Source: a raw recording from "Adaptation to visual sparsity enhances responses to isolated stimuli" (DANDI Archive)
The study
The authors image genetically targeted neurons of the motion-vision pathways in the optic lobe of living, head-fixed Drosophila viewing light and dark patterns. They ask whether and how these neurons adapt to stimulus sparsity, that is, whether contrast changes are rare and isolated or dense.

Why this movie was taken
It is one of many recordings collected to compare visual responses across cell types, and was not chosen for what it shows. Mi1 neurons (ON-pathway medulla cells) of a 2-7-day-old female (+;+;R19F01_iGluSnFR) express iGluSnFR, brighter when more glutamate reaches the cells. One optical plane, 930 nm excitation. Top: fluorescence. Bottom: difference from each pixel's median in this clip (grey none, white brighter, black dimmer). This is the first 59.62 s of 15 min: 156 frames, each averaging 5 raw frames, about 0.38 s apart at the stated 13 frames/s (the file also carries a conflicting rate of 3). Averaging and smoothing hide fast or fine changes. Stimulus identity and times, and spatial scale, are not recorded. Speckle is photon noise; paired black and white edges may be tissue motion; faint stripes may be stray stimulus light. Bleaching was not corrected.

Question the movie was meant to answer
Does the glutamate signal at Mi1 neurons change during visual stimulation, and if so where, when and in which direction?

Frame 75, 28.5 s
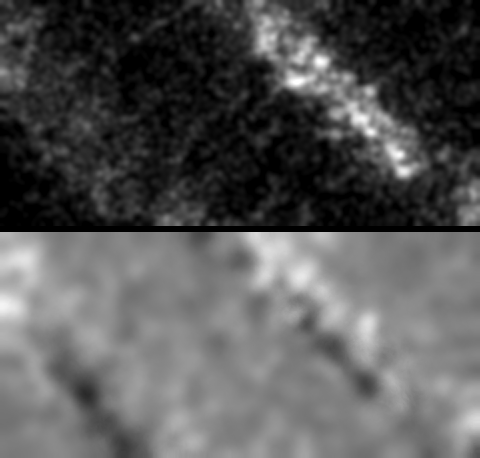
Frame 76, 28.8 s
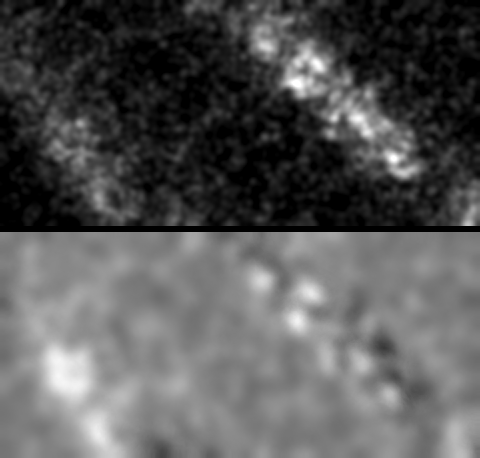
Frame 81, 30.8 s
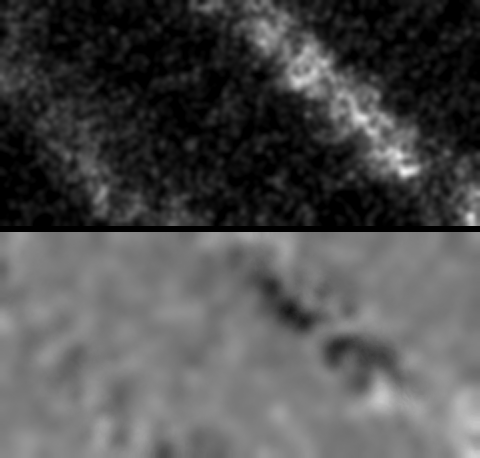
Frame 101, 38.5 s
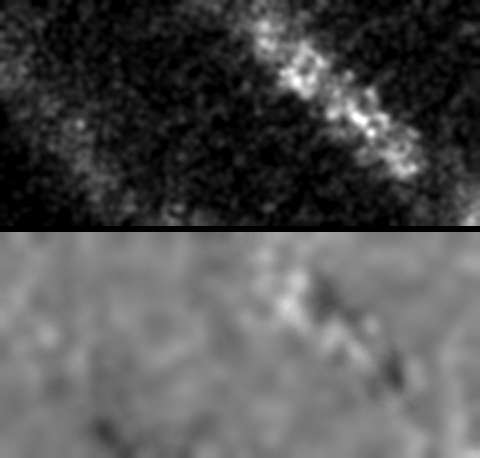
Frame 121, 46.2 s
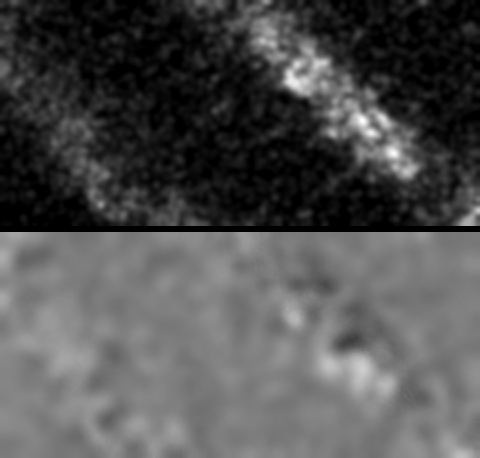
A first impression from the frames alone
The Mi1 processes run obliquely, so the strong layer's upper columns probably belong with the faint layer's middle and lower columns. Seen: the thin processes between the layers (for example 15.4, 23.8, 25.4 s) slant across both bands. Followed from the upper part of the strong layer, they head toward the middle or lower part of the faint layer. The faint layer's upper end would then belong to columns whose strong-layer arbors lie outside the field. This challenges the notes' pairing of 'upper with upper' and 'lower with lower'. Timing partly supports the new pairing: at 39.2 s the strong layer's upper columns gain together with the faint layer's lowest columns, before the faint upper end. At 47.7 s much of the strong layer is already bright while the faint middle is still dim, as expected if an upward-moving stimulus crosses the strong layer's columns first. The 28.5 s and 48.5 s gains in the strong layer's upper columns fit less well and may include displacement. Inference: the two layers may sample one longer stretch of the retinotopic map, so an apparent lead of one layer need not mean a synaptic delay.

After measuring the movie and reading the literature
Slanted crop offsets columns between two layers
In this recording, thin nerve processes lead from the upper part of one glowing band to the middle and lower part of the other, mainly because both bands cross the picture diagonally and are cut off by its edges, but the timing of the glutamate signals did not confirm which parts see the same point in space.

Mi1 is a columnar medulla cell whose trunk links matching points of the visual map at several depths. The first reader proposed that the strong band's upper columns belong with the faint band's middle and lower columns because the processes run obliquely, and that timing partly agrees.

What could not be tested comes first. One plane without stimulus times allows neither following whole cells nor mapping receptive fields, and the timing test that could be run did not support the pairing.

The anatomical pairing is likely. Two processes could be followed by eye. Of 17 orientation-following tracks in this movie, 11 reached the faint band: 8 in its lower half, 3 just above the middle, none in the upper third; the other 6 left the field. These tracks are not independent axons. Three of four other testable movies look alike (8/10, 8/9, 12/15), and one gives 0/6 where processes are barely visible. The reason is not mainly obliqueness. The processes are about 8.5 degrees from perpendicular overall, varying with depth, and tilt the wrong way to create the offset. The field cuts two diagonal bands at different column ranges.

Timing gives a split result. At 39 s, the traced pairing gives -0.08 to +0.16 s and upper-with-upper a faint lag of 0.17-0.30 s, although an earlier fit gave the traced pairing a lead of 0.15+-0.11 s. At 48 s, upper-with-upper gives about zero and the traced pairing a faint lead of 0.16-0.33 s. At 47.7 s the wave is further up the faint band than the strong one, against the reader's account. Correlation between positions has no peak here and conflicting offsets elsewhere, although the method does detect local signal within a layer. Different glutamate inputs at the two depths might explain this; that is inference.

Could processing have produced it? The offset is partly a product of excerpting: the imaging field and the crop of blank borders set which columns are seen. Averaging over the clip blurs drift, but both halves of the clip give similar shifts (-19 and -16 px). Five-frame averaging (0.38 s) is coarser than the lags discussed. Rotation or mirroring would not change which parts connect. My band lines were drawn by hand.

The principle is already known: PMC12488493 carries column identity from M5 to M10 along each Mi1. What remains is a caution for this and similarly cropped recordings: do not match columns by rank within a band. Whether retinotopy explains any layer lead is untested. The source text beyond its abstract was not available.

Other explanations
(1) Upper-with-upper pairing (offset -113 px), about 8%. For: at 48 s it gives near-zero lag (-0.09 to +0.04 s over 6 analyses), while the traced pairing makes the faint layer lead by 0.16-0.33 s. Against: at 39 s it gives a faint lag of 0.17-0.30 s, against -0.08 to +0.16 s for the traced pairing; no track lands in the faint upper third. An earlier 39 s fit gave the traced pairing a faint lead of 0.15+-0.11 s (0.27 s over four overlapping positions), which weakens this event.
(2) Different glutamatergic inputs at the two depths (probably L1 in M5; Mi9 and others in M9-M10: general knowledge, untested), so timing cannot reveal pairing. For: the sweeps disagree, and the faint band of rec_16123700 dims while others brighten. About 55% as the reason the timing test fails; compatible with the anatomy.
(3) Motion or stray light. The 39 and 48 s sweeps survive registration and row-wise background subtraction (14-110%), and the faint-band trace agrees with one other fly (r 0.37, 0 of 72 shifts as large), but across all pairs synchrony is mixed. About 5-10%; the 28.5 s strong-band gain stays ambiguous.
(4) Processes not Mi1 axons: about 5%, a Mi1 driver labels them.

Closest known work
Nearest: PMC12488493 (passages read). All Mi1 cells by EM, one per column, arbors in M1, M5 and M9-M10; M5 and M10 column markers computed separately, with grid identity assigned in the more regular M5 and carried to M10. Same: column identity across layers must be followed along the cell. Different: EM of one brain, no glutamate signal, no cropped imaging field. Left as new: only the offset for this recording's field, an analysis caution.
PMC3088675 (passages read): candidate glutamatergic cells and layers; no timing.
PMC6079023 (passages read): L1 inhibits Mi1, calcium in layers 8-10; no two-layer mapping.
PMC10250197 (opened, no match to search words). PMC5435463 and PMC6797552: seen in search listings only, not opened.

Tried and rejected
Phase_cross_correlation failed on an argument; plain cross-correlation used instead. Minimal-cost tracing jumped through the strong band from several starts, replaced by orientation following. One offset table was empty from a bin mismatch, redone. Correlation against offset, main movie: raw r 0.15-0.35 at lag 0 for all offsets; with each band's common signal removed, no peak (best 0.06 at +40 px, P=0.50), although two halves of the same layer do show a local peak (0.15-0.20). Others peak at -40 (P=0.02), +40 (P=0.01) and -160 px (none of 500 shifts as large), while orientation predicted about -25, -56, -67 or -17, -45, -32: only the first is near, so these P values do not identify columns. The 28 s event: no consistent sweep, faint lag +0.13+-0.12 s. Claim from my first version withdrawn: that events fall at the same times in all flies. Trace correlations over 18-52 s: strong 0.22-0.37, 1 of 6 pairs below P 0.05; faint 0.37 (main and rec_16123737) down to -0.48, 2 of 6 pairs clear, one of them negative. Also withdrawn: '4 of 4' movies for the geometry.

